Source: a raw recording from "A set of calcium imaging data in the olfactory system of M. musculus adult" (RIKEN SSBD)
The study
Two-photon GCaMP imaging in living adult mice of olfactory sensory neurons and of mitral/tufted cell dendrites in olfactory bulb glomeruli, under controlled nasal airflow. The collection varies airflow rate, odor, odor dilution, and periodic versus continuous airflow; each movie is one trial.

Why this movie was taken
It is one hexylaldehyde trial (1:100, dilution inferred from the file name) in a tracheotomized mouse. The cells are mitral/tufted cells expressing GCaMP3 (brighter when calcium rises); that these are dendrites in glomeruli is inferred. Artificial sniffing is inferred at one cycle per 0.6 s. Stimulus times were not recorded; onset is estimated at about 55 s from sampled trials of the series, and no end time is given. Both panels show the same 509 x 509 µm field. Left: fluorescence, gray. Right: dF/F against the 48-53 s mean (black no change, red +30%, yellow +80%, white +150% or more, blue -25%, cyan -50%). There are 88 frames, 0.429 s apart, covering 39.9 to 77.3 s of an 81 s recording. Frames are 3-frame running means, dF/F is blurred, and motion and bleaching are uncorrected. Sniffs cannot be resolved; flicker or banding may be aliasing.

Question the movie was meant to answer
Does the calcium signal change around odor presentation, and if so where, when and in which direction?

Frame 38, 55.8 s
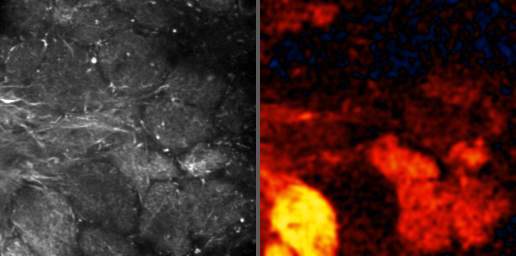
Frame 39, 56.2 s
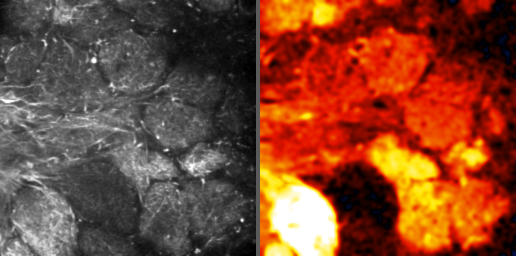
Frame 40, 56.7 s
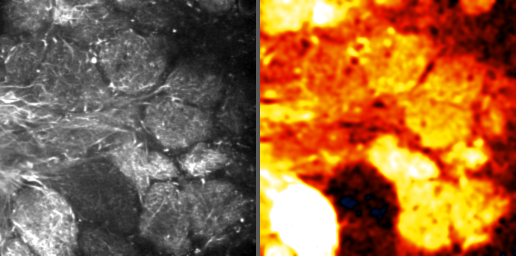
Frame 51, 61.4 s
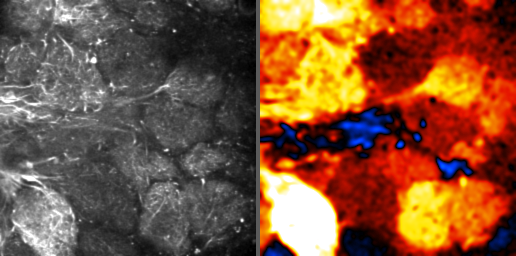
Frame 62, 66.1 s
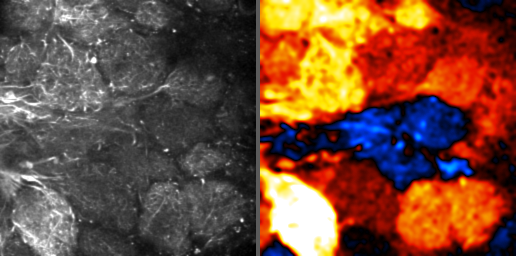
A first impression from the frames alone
Suppression starts inside the bundle near peak excitation, then takes in neighbouring glomeruli one by one. Frames: calcium falls below baseline in the bundle core at about 58.0 s, while almost everything around it is still strongly excited. The deficit is clear there by 60.1 s. The bundle-end glomerulus crosses baseline near 64 s and the elongated tuft about a second later, forming one contiguous sub-baseline territory by 66.1 s. Both glomeruli had been strongly excited. Background does not predict an orderly, contiguous conversion over several seconds. Inference: inhibition could be building through shared interneurons, tonic airflow input could be lost at different rates, or separately decaying responses could simply cross zero in sequence. GCaMP3 decay alone is too fast to set this pace.

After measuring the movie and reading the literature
Calcium falls together, crossing baseline at different times
During a long smell in one recording, one patch of the mouse olfactory bulb lights up briefly and then dims below its starting level; the dimming seems to spread from spot to spot, but all of the patch starts dimming within about a second and its parts pass their starting level at different times.

What could not be tested comes first: there is one trial, no other movie, no structural channel and no image of the sensory terminals. Repeatability and cause are open.

When odor reaches this bulb, nearly the whole field brightens. Some mitral/tufted regions stay bright for about 12 s. Others, along a fibre bundle and beyond its end, flash and then dim below their starting level. The first reader saw the dimming begin in the bundle and convert neighbours in turn.

The dimming is real. The bundle core crosses baseline at about 58.5 s and sinks to -20% by 66.5 s; the glomerulus at its end and the elongated tuft reach -10 to -15%, against 2% noise. Drift is below 0.35 pixel and the pre-odor signal is nearly flat. A small depth change cannot be excluded for the core's late, persistent loss.

The orderly march is not supported. All 50 tiles of the territory peak within one frame of 57.1 s and fall fastest at 57.5-58.4 s. A line fitted before 62.5 s predicts the later crossing within 1 s in 30 of 35 late tiles. Glomerulus and tuft cross together within error, and a separate patch 200 um from the core crosses four seconds before the glomerulus at 160 um. The staggered crossings mainly reflect different peaks, floors and decay rates.

Some measurements go the other way. Crossing time still rises with distance from the core after peak and floor are allowed for (partial rho 0.40), and 9 of 14 tuft tiles, against 1 of 17 glomerulus tiles, speed up at 63-65 s. A second, delayed suppression in the tuft is therefore possible. A rise at presumed odor end is not specific: 13 of 50 territory tiles rise, 13 fall, and 37 of 121 weakly responding tiles elsewhere rise too.

Processing matters. Three-frame averaging hides onset differences below about a second, so a faster spread is not excluded. Blur and out-of-focus light could join separate regions into one patch. The dF/F zero line itself turns smooth decays into an apparent front; it does not create the below-baseline loss.

Loss of ongoing signal is seen; whether it is inhibition or reduced sensory drive is untested. The nearest paper opened, PMC8059884, already reports biphasic and suppressive glomerular responses, with M/T suppression nearly always accompanying reduced glutamate; PMC11908152 shows excited and suppressed glomeruli together. Only the grouping of adjacent regions and the tuft's late step would be new. The source paper was not found.

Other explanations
1. Inhibition spreading contiguously from the bundle over seconds. FOR: connected territory, core first, distance correlation (rho 0.73, partial 0.40). AGAINST: 50/50 tiles begin falling together; the glomerulus's fall only slows (-19, -9, -6, -6, -3 %/s; 1 of 17 tiles speeds up, 8 slow); the 200 um patch precedes the 160 um glomerulus. About 0.07. A spread faster than the one-second smoothing is not excluded.
2. Delayed second-stage suppression in the tuft on top of decay. FOR: 9/14 tuft tiles re-accelerate, 0/14 slow; steps up of +6% (tuft) and +13% (separate patch) near 69 s, when odor presumably ends. AGAINST: one trial; possible sniff aliasing; only 13/50 territory tiles step up by >3% while 13/50 step down, and 37/121 weakly responding tiles outside also step up, so rebound is not specific. About 0.2; compatible with the main explanation.
3. Sensory adaptation or loss of airflow-driven drive differing by receptor. FOR: published M/T suppression usually accompanies reduced glutamate (PMC8059884). AGAINST: receptor input not imaged here. About 0.5 as main cause of the floors.
4. Focus, bleaching or motion. AGAINST: little lateral drift, nearly flat baseline, region-specific sign; fibres dim more than gaps. About 0.05 for the odor-period dip; about 0.2 as a contributor to the persistent late core deficit.
5. Out-of-focus mixing, blur and averaging: could merge separate regions into one patch and produce graded crossing times at their borders. Possible, not testable here.

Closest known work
Nearest opened: PMC8059884 (passages): glutamate and calcium imaging of M/T dendrites in glomeruli; adapting, suppressive and biphasic responses over repeated inhalations (biphasic glutamate signals in 26/748 glomerulus-odor pairs), M/T suppression nearly always with reduced glutamate. Same: excitation then suppression in single glomeruli, neighbours diverging over time. Differs: other indicators and 3-4 s odor, versus about 12 s inferred here. Left as new: only the grouping of several adjacent biphasic regions and the tuft's late second step, in one trial.
PMC11908152 (opened, passages): excited and suppressed M/T glomeruli in one field, suppression growing with excitation; interglomerular inhibition model. Differs: awake mice, concentration series, no within-trial conversion order in the passages read.
PMC4585128 (opened, passages): glomerular habituation after 30 s odor, attributed to the periphery. Differs: wide-field, tests later pulses, no below-baseline phase in the passages read.
PMC3610170 (opened, passages): GCaMP2 M/T glomerular dynamics; no matching sequence in the passages read.
PMC6367436 (abstract listing only): lateral inhibition comes from a handful of unorganized surrounding glomeruli.
PMC13116878 (abstract listing only): glomerulus-specific basal activity partly driven by airflow.

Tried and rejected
Slow spread from the core: rejected as main explanation (common fall onset 50/50 tiles, 200 um patch before 160 um glomerulus), though a residual distance relation remains (partial rho 0.40). Glomerulus then tuft order: not separable, reverses with threshold. Rebound at odor end as proof of active suppression: dropped, not specific (13/50 up, 13/50 down, 37/121 outside up). Lateral motion, repeated frames, bleaching: rejected. Focus shift: not supported for the odor-period dip, not excluded for the persistent core loss. Strict shared-kinetics model: approximate only, misses the tuft's second step. Gray-panel ratio versus dF/F: correlation 0.68-0.93 but slope 0.34-0.59, probably because the contrast stretch subtracts a floor, so gray was not used for amplitudes. A further search was refused, limit reached.

